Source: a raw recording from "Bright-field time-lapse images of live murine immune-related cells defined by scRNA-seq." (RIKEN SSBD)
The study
The depositors filmed single live mouse cells in bright field, then isolated them with an automated cell picker and profiled them by single-cell RNA sequencing, which gave each cell its type. One set covers three cell lines (T cell, leukemia, hematopoietic progenitor); another covers primary blood mononuclear cells.

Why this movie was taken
It is one of many recordings pairing a cell's appearance over time with its sequencing-defined type, and was not chosen for any event. This cell was typed as the leukemia line; the three lines were apparently imaged as a mixture (inferred from the file name). Greyscale transmitted light, Nikon Ti2-E inverted microscope, 20x objective, one focal plane. There is no fluorescent marker; brightness is optical contrast and depends on focus. 30 frames, 1 min apart, 0 to 29 min. The field is a 32 x 32 µm crop, enlarged 4x (0.08 µm per pixel as shown), with fixed contrast and no frames dropped or averaged. The crop appears re-centred on the cell in each frame (inferred), so travel across the dish cannot be read. No treatment, stimulus or control is recorded; medium, temperature and substrate are unknown.

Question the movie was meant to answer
What do this cell's shape, outline and internal texture look like over 29 min, and do they change?

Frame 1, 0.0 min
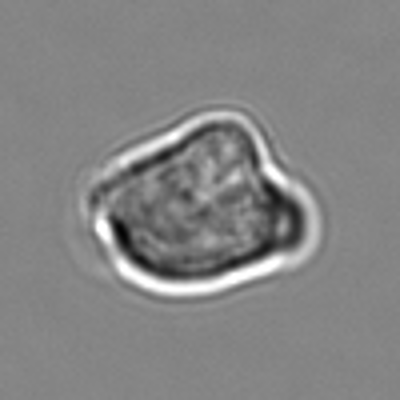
This is a single mouse leukemia-line cell, a blood-lineage cell that normally grows loose or weakly attached. In such cells a thin actomyosin cortex beneath the plasma membrane sets the shape. Even cortical tension rounds the cell, whereas local actin assembly pushes out lobes, and local weakening of the cortex or its membrane attachment lets pressure inflate blebs. A large nucleus usually fills much of the interior, with mitochondria and vesicles packed around it. Nothing is labelled, so contrast comes from refractive index and focus. With no stimulus recorded, the movie tests how much this cell reshapes itself unprompted over 29 minutes.

At the start the cell is polarised rather than round, roughly 17 by 13 µm, so its cortical forces are uneven. One end tapers to a blunt point, while the opposite side carries a broad shoulder and, across a shallow notch, a smooth rounded lobe with little granular content. That lobe could be a bleb, an actin-driven protrusion or a trailing uropod-like knob; one frame cannot separate them or give a direction of travel. The continuous, sharp outline and fine, mottled interior suggest an intact, probably living cell, with no furrow or condensed chromosomes to indicate division. The nuclear border cannot be traced with confidence.

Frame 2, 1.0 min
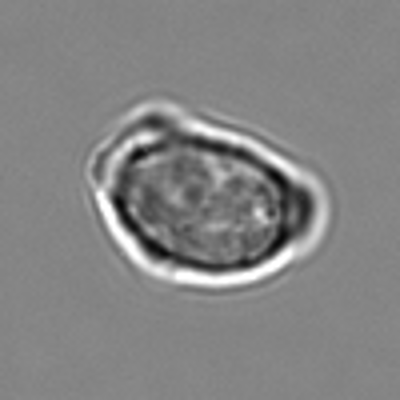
Within a minute the cell has remodelled much of its surface and moved. It has lost the broad shoulder, and the granular body is now a smoother oval, as expected if cortical tension evened out there. At the formerly tapered end a thin, clear cap now stands about 2 µm beyond the body, along roughly 8 µm of its edge. The body's own boundary still runs beneath it, so organelles have been kept out.

A bleb could look like this, with membrane lifted off a cortex that remains behind, but so could a thin actin-rich sheet. The cap's low, wide, slightly angular outline does not favour a simple spherical bleb. The smooth lobe at the other end persists, broader and shallower. The two ends are probably not equivalent: judged against the fixed background texture, the cell shifted about 3 µm toward the capped end, so the cap may be a front and the lobe a trailing end. One step could still be passive.

The internal granules are also rearranged, which fits cytoplasm shifting with the shape change. A loosely attached cell could instead have rolled, bringing other surfaces into profile; one-minute sampling cannot exclude that.

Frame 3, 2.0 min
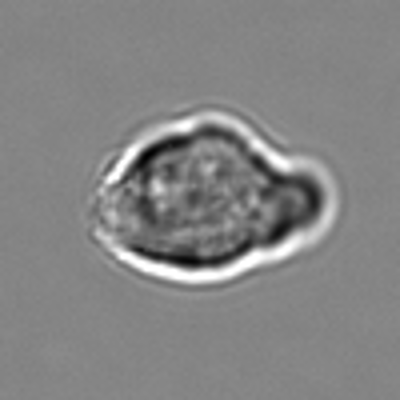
The cell now has two unlike ends, a pattern that fits front-rear polarisation better than one minute ago. The clear cap is gone, and the same end is now a tapered zone about 4 µm long with granular texture reaching almost to its tip. Either organelle-bearing cytoplasm flowed into the protrusion, or the cap retracted and a new one formed within the minute. Its faint, slightly ragged margin would suit a thin, actin-driven sheet spreading on the substrate, though a tilted edge would look similar.

At the opposite end the smooth lobe has become a knob, reaching 4-5 µm beyond a waist in the body. Local actomyosin contraction could narrow such a neck and push cytoplasm into the knob. Crawling T cells extend a thin front and retract a rear uropod (PMC2808253), and this cell moved about 2 µm further away from the knob, as it should if the knob trails. A bleb remains possible from shape alone. The waist is not evidence of division. One flank also bulges, so rolling may contribute.

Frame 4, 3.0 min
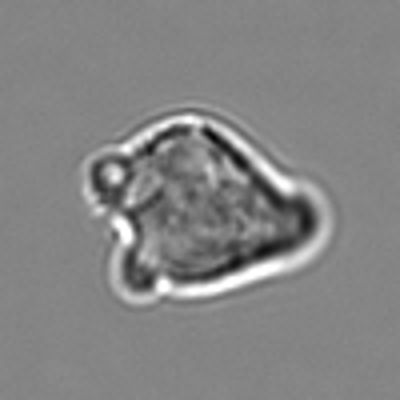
The cell has broken up its thin, sheet-like end, and two separate lobes about 3.5 µm wide now stand at its corners, with the edge between them drawn in as a deep notch. Probably actin assembly, or pressure, kept pushing at two sites while the middle retracted or contracted; leukocyte fronts often split like this into competing protrusions. The ring-like look of one lobe, with a bright centre, suggests a rounded knob thicker than the earlier sheet, so a bleb or folded-up ruffle is possible. A small oval outline behind it could be a membrane fold or a vacuole. The body advanced only about 1 µm, as might happen if two fronts pulled against each other.

At the opposite end the waist has gone. The knob now merges into a blunt cone with nearly straight flanks, and granular cytoplasm reaches closer to its tip. The neck constriction was therefore transient, which argues further against division. The ends remain unlike and the cone still lies at the trailing end, which keeps front-rear polarity plausible, though rolling could still contribute.

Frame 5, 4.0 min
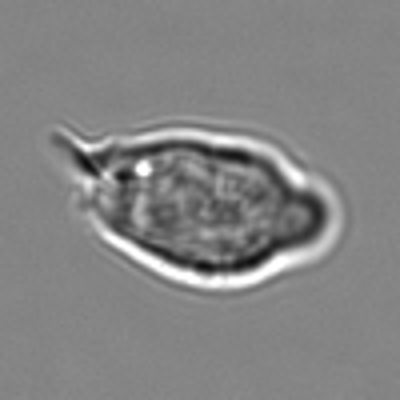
The cell has elongated into a spindle about 19 µm long and exchanged its two corner lobes for one narrow projection, so neither lobe was a stable structure. The projection is 1-1.5 µm wide and reaches about 4 µm past the body, beside a faint, ragged edge where the deep notch had been. It is too thin and straight for a bleb. An actin-rich sheet folded up and seen edge-on is likely. A retraction fibre stuck to the substrate would look similar, but the cell has moved about 6 µm toward this end since the start, and such fibres are left behind a cell rather than ahead of it.

At the other end the smooth, granule-poor knob has re-formed behind a shallow neck. Its repeated return at the trailing end suggests a lasting polarity, probably with contractile cortex at the neck, and fits a uropod better than a one-off bleb.

A new refractile spot about 1.4 µm across lies near the projection's base. It could be a vacuole, a lipid droplet or a membrane fold; if a vacuole, it may reflect ruffle closure, but one frame cannot show this.

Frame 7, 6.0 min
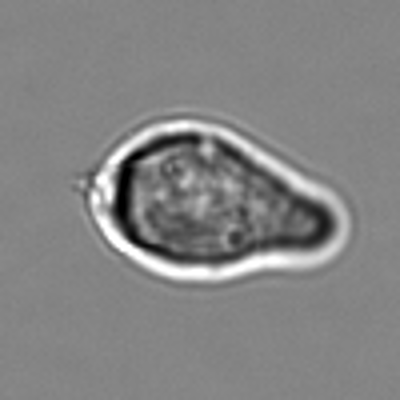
The cell has made its fastest sustained advance so far, about 9 µm in two minutes, with the changeable end leading and the knob trailing, which strongly strengthens the case for front-rear polarity. By 5 min the narrow projection had given way to a broad, blunt lobe with a pointed corner and granular cytoplasm inside. That fits a sheet unfolding better than a retraction fibre. By 6 min this end was rounded, with a clear crescent about 2 µm deep and a tiny speck beyond it, perhaps a retracting remnant. The leading edge nonetheless moved about 3 µm forward over the dish in that minute, so the lobe was less withdrawn than filled, as the body flowed up into it.

The knob has become a longer, tapered tail, making the cell pear-shaped. Its tip moved forward about 4 µm as the front advanced, as a uropod drawn along by rear contraction would.

The refractile spot persists, dimmer, and now lies 4-5 µm nearer the tail along one flank. If it is the same body, a vacuole or droplet fits better than a passing fold, perhaps carried by cortical flow. From 5 to 6 min it and a dark granule near the opposite flank kept similar spacing, arguing against substantial rolling in that minute.

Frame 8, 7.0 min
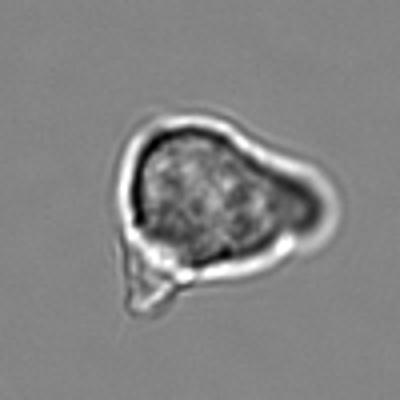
The cell has thrown out a new thin, triangular protrusion about 5 µm long and 5 µm wide at its base, but away from the point opposite the tail: it now stands well round toward one flank. The former leading end, where the clear crescent lay, has smoothed into a rounded contour. The cell slowed to about 2 µm in this minute and veered toward the protrusion's side, which suggests the new site is steering it. The protrusion's flat, granule-free interior and bright ridge along one margin fit an actin-rich sheet with a folded or thickened edge better than a pressure-inflated bleb. A membrane web left stretched from an adhesion is still possible.

The tail has shortened and broadened at its base, with a sharp notch on one side, and the whole body is more compact. The rear margin moved about 3 µm forward while the front gained nothing, so the cell shortened from behind, probably by cortical contraction drawing cytoplasm out of the tail. The granule-poor knob remains, so polarity persists while the protrusive site wanders.

The refractile spot and dark granule can no longer be matched confidently, so partial rolling or a focus change could explain some of the apparent relocation.

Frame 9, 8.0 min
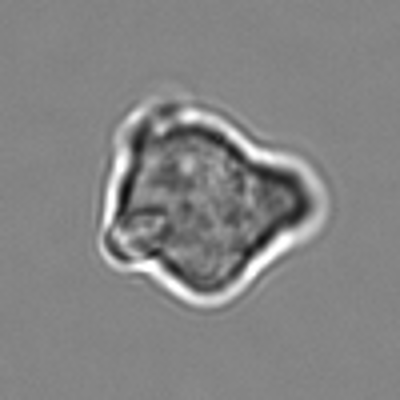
The cell has gone from one dominant protrusion to several at once, around a tail that persists, so its protrusive activity is now spread over much of the surface. The thin triangle is gone. Near its base stands a rounded lobe about 4-5 µm across, whose curved inner border can be traced over the granular body, so the lobe overlaps the cell above or below. The sheet probably folded back as a ruffle, though a newly inflated bleb is possible. A ruffle can close into a macropinosome, but no closure is visible.

Between this lobe and the tail, the flank has bulged into a blunt corner filled with granular cytoplasm, and a small clear cap has appeared at another corner. The nearly straight or concave edges between corners suggest cortical tension between sites that are pushing outward or adhering.

The tail is shorter and blunter, with shallow concavities on both sides. It remains the most durable feature and still trails. The cell moved only about 1.5 µm, toward the side with the lobe and bulge, as expected if no single front has won.

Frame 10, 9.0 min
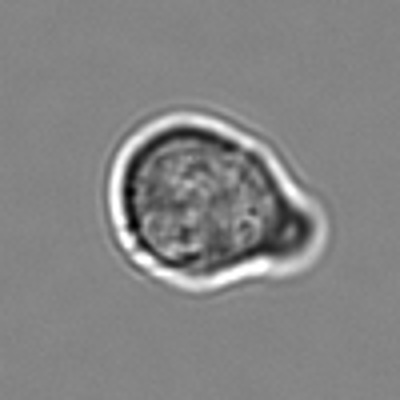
The cell has withdrawn all its scattered protrusions within a minute and rounded up, leaving only the tail. Rounding at this speed fits cortical actomyosin tension evening out over the body as actin-driven pushing, and perhaps adhesion, lapsed together. The body is now a nearly smooth circle about 12 µm across, without the corners, clear cap or overlapping lobe. A short bright-and-dark fold near the lobe's former site may be its remnant. Front and rear also shifted together about 6 µm sideways, nearly at right angles to the tail. A cell that had lost its grip could slide or roll like this, but a stage step is possible, so I do not count it as crawling.

The tail has become a compact knob about 3 µm long on a broad base. The granular body's margin curves across that base, so organelles have apparently drawn back into the body, as tail contraction would do. The knob's dim, soft rim, a feature of this end from the start, suggests it is lifted above the focal plane. Its survival through this collapse, after trailing the earlier advance, strengthens the case for a uropod.

A ring about 2 µm wide now lies near the tail base. It could be a vacuole, but it cannot be linked to the vanished lobe or the earlier refractile spot.

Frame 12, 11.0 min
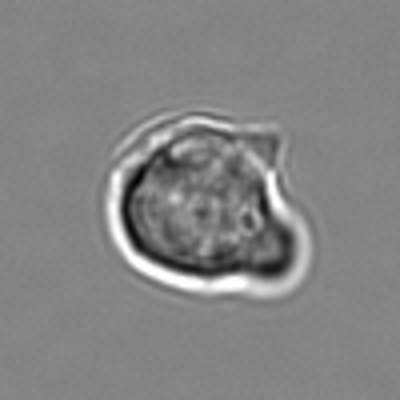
The cell has resumed protruding after its brief rounding, so the collapse was a pause rather than a shutdown. By 10 min a faint, thin sheet about 4 µm wide had emerged opposite the tail. By 11 min a low clear rim lies along that side, and a separate granule-free triangle about 3 µm long stands on the flank nearer the tail. The body's margin remains visible beneath the triangle, and its straight edges and sharp corner favour an actin-rich sheet, perhaps anchored at its tip, over a bleb. The cell crept only about 2 µm in these two minutes, toward the side with the sheet and rim, so pushing returned before fast travel.

The tail persists, now shorter and about 5 µm wide with mottled contents, so cytoplasm has probably flowed back into it. It has also swung about 30° round the cell since 8 min, so the rear is being repositioned rather than fixed. Its return to a broad lobe suggests variable contraction at a lasting pole.

A very bright central patch about 2 µm across appeared only at 10 min. A dorsal ruffle or focusing by a domed surface fits better than a stable organelle. A similar ring lies near the tail base at 9 and 11 min, compatible with a vacuole, but its identity is not secure at 10 min.

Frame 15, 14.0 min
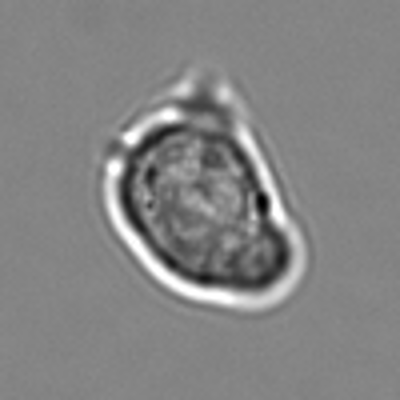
The cell went through a second cycle of withdrawal and renewed protrusion, yet kept advancing about 6 µm with its tail trailing. By 12 min the triangle and clear rim had been withdrawn, leaving a smooth, cone-like body with only a small fold opposite the tail. The body stayed largely smooth at 13 min, with just a thin clear rim about 1 µm deep on the leading flank. It still moved about 2.5 µm per minute over these two minutes, so a smooth outline did not mean a resting cell; a low leading rim and rear contraction may have sufficed.

By 14 min the cell had extended a protrusion about 4 µm long, well round from the point opposite the tail, and its path bent toward that side. A faint web joins the protrusion's side to a small corner, which fits a thin actin-rich sheet better than a bleb. Its blurred, forked tip may be lifted off the substrate like a ruffle.

The tail broadened and filled with mottled cytoplasm, so its neck has probably relaxed. A dark spot about 1.5 µm long, hinted at by 13 min, sits at the former notch; a membrane fold or vacuole is possible. The earlier ring cannot be followed through 12 min, so the two cannot be linked.

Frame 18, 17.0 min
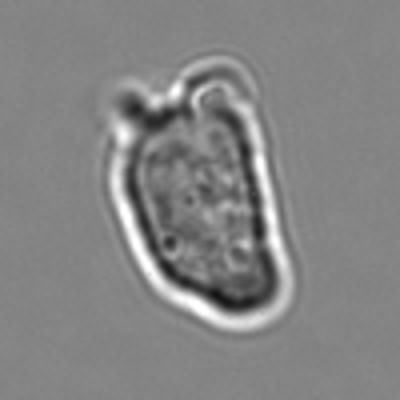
The cell made a sustained advance of about 8 µm in three minutes, turning as its protrusive activity moved around the leading end. By 15 min it had withdrawn the forked protrusion, leaving a finely ridged ruffle-like fold at the neighbouring corner. By 16 min only a small knob on the flank and a faint, out-of-focus web remained. By 17 min the body had lengthened and narrowed, with a dark, blurred knob at one corner and a clear, rounded lobe about 6 µm wide beside it. The lobe's smooth rim and inner arc could mark a bleb over retained cortex or a curled, cup-like ruffle; the preceding web slightly favours the latter. The path has bent by roughly 45° from the 11-13 min heading, and the tail has swung round after it, as expected if the front steers and the rear follows. In neutrophil-like cells, sheet-like pseudopods matter especially for turning (PMC5614560).

The dark spot at the notch appears to become a ring about 2 µm wide and shift into the tail base. A vacuole formed from a membrane fold would fit, though uptake was not seen. A granule along the opposite flank also shifts tailward, and both remain in view, arguing against substantial rolling. The notch has nearly vanished, probably as the neck relaxed.

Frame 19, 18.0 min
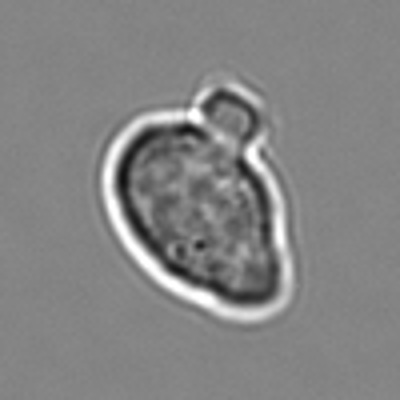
The cell has consolidated its activity opposite the tail into a single thick lobe. The dark knob at the other corner is gone, and the body there has rounded into a smooth, broad contour, probably because cortical tension took over as local pushing stopped. Advance has slowed to about 1.4 µm in this minute, from nearly 4 µm in the last, and the leading edge gained no ground, so the lobe is not carrying the cell far.

The surviving lobe, about 5 µm wide and 4 µm long, probably derives from the clear one beside that knob. Its strong, body-like edge suggests a thicker structure than the earlier sheets. It holds few granules, sits on a slight neck, and a faint bright line crosses its base. A bleb pushed out past remaining cortex would fit, so my earlier slight preference for a curled ruffle is weakened. The angular tip still allows an actin-driven lobe.

The tail persists as a blunt cone, making the cell pear-shaped. The ring near its base is no longer distinct. A ringed granule remains along the opposite flank, but a second dark granule now lies about 1.5 µm away; focus or partial rolling could have revealed it.

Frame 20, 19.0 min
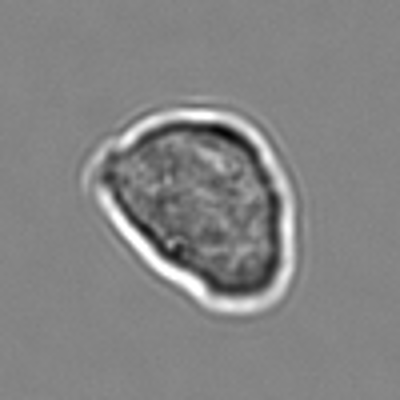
The cell has stopped advancing and switched its protrusive site again: it reabsorbed the thick lobe within a minute and began a new, much thinner protrusion at the opposite corner of the same broad end. The membrane over the lobe's former site is now a smooth arc, as expected if cortical actomyosin pulled its contents back. Blebs in other cells retract over 1-2 min (PMC4632591), but a collapsing actin-rich lobe would look similar. The cell slipped back about 1 µm toward its tail, partly through losing the lobe, so its forward drive has lapsed before the tail has gone. A bright streak about 2-3 µm long beneath the lobe's site could be a leftover membrane fold.

The new protrusion is a faint cap about 4 µm wide and under 2 µm tall, breaking an otherwise sharp outline where cortical tension had seemed to prevail. Its weak edge suits an early actin-rich sheet, though a small bleb is possible.

The tail persists, broad and mottled, with a slightly clearer notch. A granule stays beside the same flank, arguing against large rolling, while its dark neighbour is no longer distinct, perhaps through local movement or focus.

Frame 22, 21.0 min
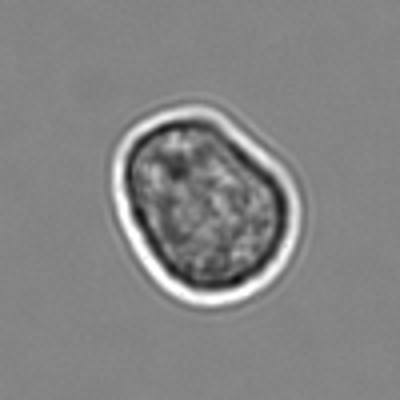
The cell has rounded up again, and this time it has taken in the tail that survived the collapse at 9 min. The notch and knob were already nearly lost in an oval outline by 20 min, and by 21 min the former tail end is a broad, smooth curve on a body about 15 by 12 µm. Probably the contractile neck relaxed while tension evened out over the cortex. The rim at this end, soft and dim while the tail stood out, became as bright as the rest by 20 min, suggesting it has settled into the focal plane. The tail was therefore a long-lived pole rather than a permanent one. The cell made no headway, slipping about 2 µm back, so front-rear polarity and travel were lost within a few minutes of each other.

The thin cap did not grow. At 20 min curved ridges and a very bright spot lay over the body beside it, then disappeared within a minute, fitting a sheet folding back as a dorsal ruffle. A dark patch and bright flecks remain nearby, but show no clear ring to support macropinosome formation. One flank has flattened, perhaps through local contraction. The flank granule is no longer identifiable, so rolling could contribute to the tail's apparent loss.

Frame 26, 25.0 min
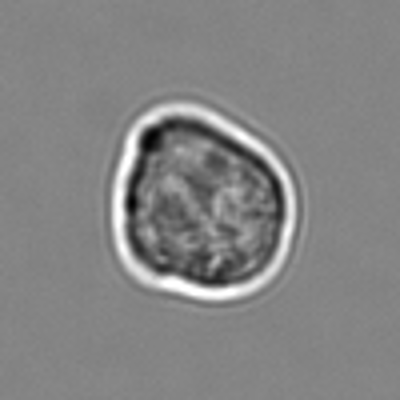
The cell has stayed in a contractile, non-protruding state for four minutes, its longest pause yet, and the tail has not re-formed. No clear cap, sheet or projecting lobe appears, so actin-driven pushing is probably low or outweighed by cortical tension. The cell ended less than 2 µm from where it was at 21 min, and its last steps were only about 0.5 µm per minute, so without a front or tail it has nearly stopped travelling.

The cortex is still active. At 22 min one flank began to indent, and by 23 min the dip was distinct while the opposite flank looked straightened, giving a slightly waisted oval. The dip then became shallower, which fits a transient band of actomyosin contraction and argues against a division furrow. By 25 min the cell had shortened into a compact, blunt-cornered body about 14 µm across, with a new shallow dip at one end.

A dark spot about 1.5 µm wide now sits in a corner of the margin, perhaps a membrane fold or vacuole. Another dark patch kept its place near one end from 22 to 24 min, arguing against much rolling then; the abrupt final change could still include some.

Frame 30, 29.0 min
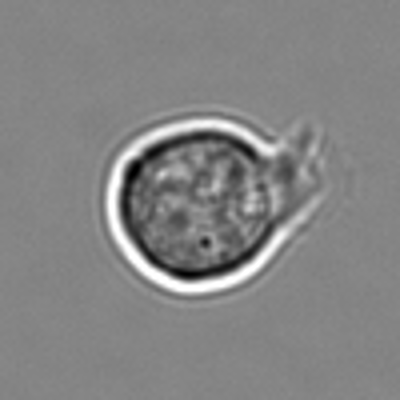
The cell ended its long contractile pause and began protruding again, in three quick steps on one side. By 26 min the corners and end dip had evened into an almost smooth circle, as rising or more uniform cortical tension would produce. By 27 min a narrow projection about 3 µm long stood out from a small base, perhaps a folded sheet. It was gone at 28 min, when only a faint fringe edged the same side. By 29 min a ragged fan about 4 µm long and 6 µm wide had grown there, its thin, creased interior fitting an actin-rich ruffling sheet better than a smooth bleb. The cell barely moved, under 1 µm per minute, so protrusion has returned ahead of any new travel.

A dark patch persists on the opposite margin, so the protrusive site probably shifted between neighbouring regions, by about 60° in two minutes, without substantial rolling. It began about 40° from where the tail last stood, not at the old front, and the tail has not re-formed, so this new polarity need not follow the old axis, unless the cell turned during the pause. Over 29 min, with no recorded stimulus, the cell alternated between rounding and protruding, with no sign of division or lysis. Its smooth outlines were temporary states, so a single snapshot would poorly represent this cell's shape.

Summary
This leukemia-line cell is shaped by competition between its contractile actomyosin cortex and local outward pushing by actin assembly or internal pressure. These forces are inferred, since nothing is labelled. From 0 to about 18 min the cell was polarised and travelled about 30 µm over the dish, judged against the fixed background texture. A blunt, mostly granule-poor tail trailed while short-lived protrusions came and went, mostly around the leading end: a narrow projection at 4 min, scattered lobes at 8 min and a thick lobe at 18 min. Most lasted only a minute or two. The path curved, and the tail swung about 60° to follow it. At 9 min the body rounded and protrusions vanished, but the tail survived and travel resumed; a sideways shift of about 6 µm in that minute may be sliding or a stage step. Forward travel stopped at about 18-19 min, and by 21 min the tail had merged into a smooth outline, probably as tension evened out. The cell then stayed almost in place without clear protrusions through 25 min, while its flanks indented and relaxed. It began protruding again by 27 min and carried a ragged fan at 29 min, away from its old front and not yet moving. Crawling fits the coupling of tail axis, heading and protrusion, though adhesion was not seen.

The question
The movie answers the question clearly for outline, partly for interior. The cell's outline changed repeatedly: tapered with a lobe at 0 min, a spindle about 19 µm long at 4 min, round with a tail at 9 min, pear-shaped with a lobe at 18 min, and nearly round with a fan at 29 min. The interior stayed finely mottled, with shifting granules, a bright spot at 4 min and a ring at 9 min. One focal plane cannot separate true rearrangement from rolling or focus change, and the nucleus could not be traced. The cell showed no division or lysis. This behaviour does not typify every leukemia-line cell: of three others filmed the same way, one stayed round and still, one stayed roundish with brief protrusions and little net travel, and one elongated strongly with lobes and tails.

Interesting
1. The tail trailed the moving cell, swung after each change of heading, and disappeared within about 2-3 min of travel stopping. That fits a uropod-like contractile rear. I have high confidence in its persistence and fairly high confidence that it trailed, but only moderate confidence in its molecular identity. Imaging myosin II and ezrin in uncropped movies would test this; inhibiting ROCK would test whether contraction maintains it.

2. The cell made two kinds of protrusion: thin, ragged sheets (29 min) and a thick, smooth lobe (18 min). Travel was slowing when the thick lobe stood out. The cell may switch between actin-driven sheets and pressure-driven blebs. I am moderately sure the forms differ, but unsure of their mechanisms. Fast imaging of F-actin and membrane, with Arp2/3 or myosin inhibition, would separate them.

3. Refractile spots and rings appeared near folding or tail regions (4, 9 and 17 min). They could be macropinosomes, lipid droplets or membrane folds; confidence is low because closure was never seen and identities were lost between frames. Fluorescent dextran uptake and a lipid dye, imaged in three dimensions every few seconds, would distinguish them.

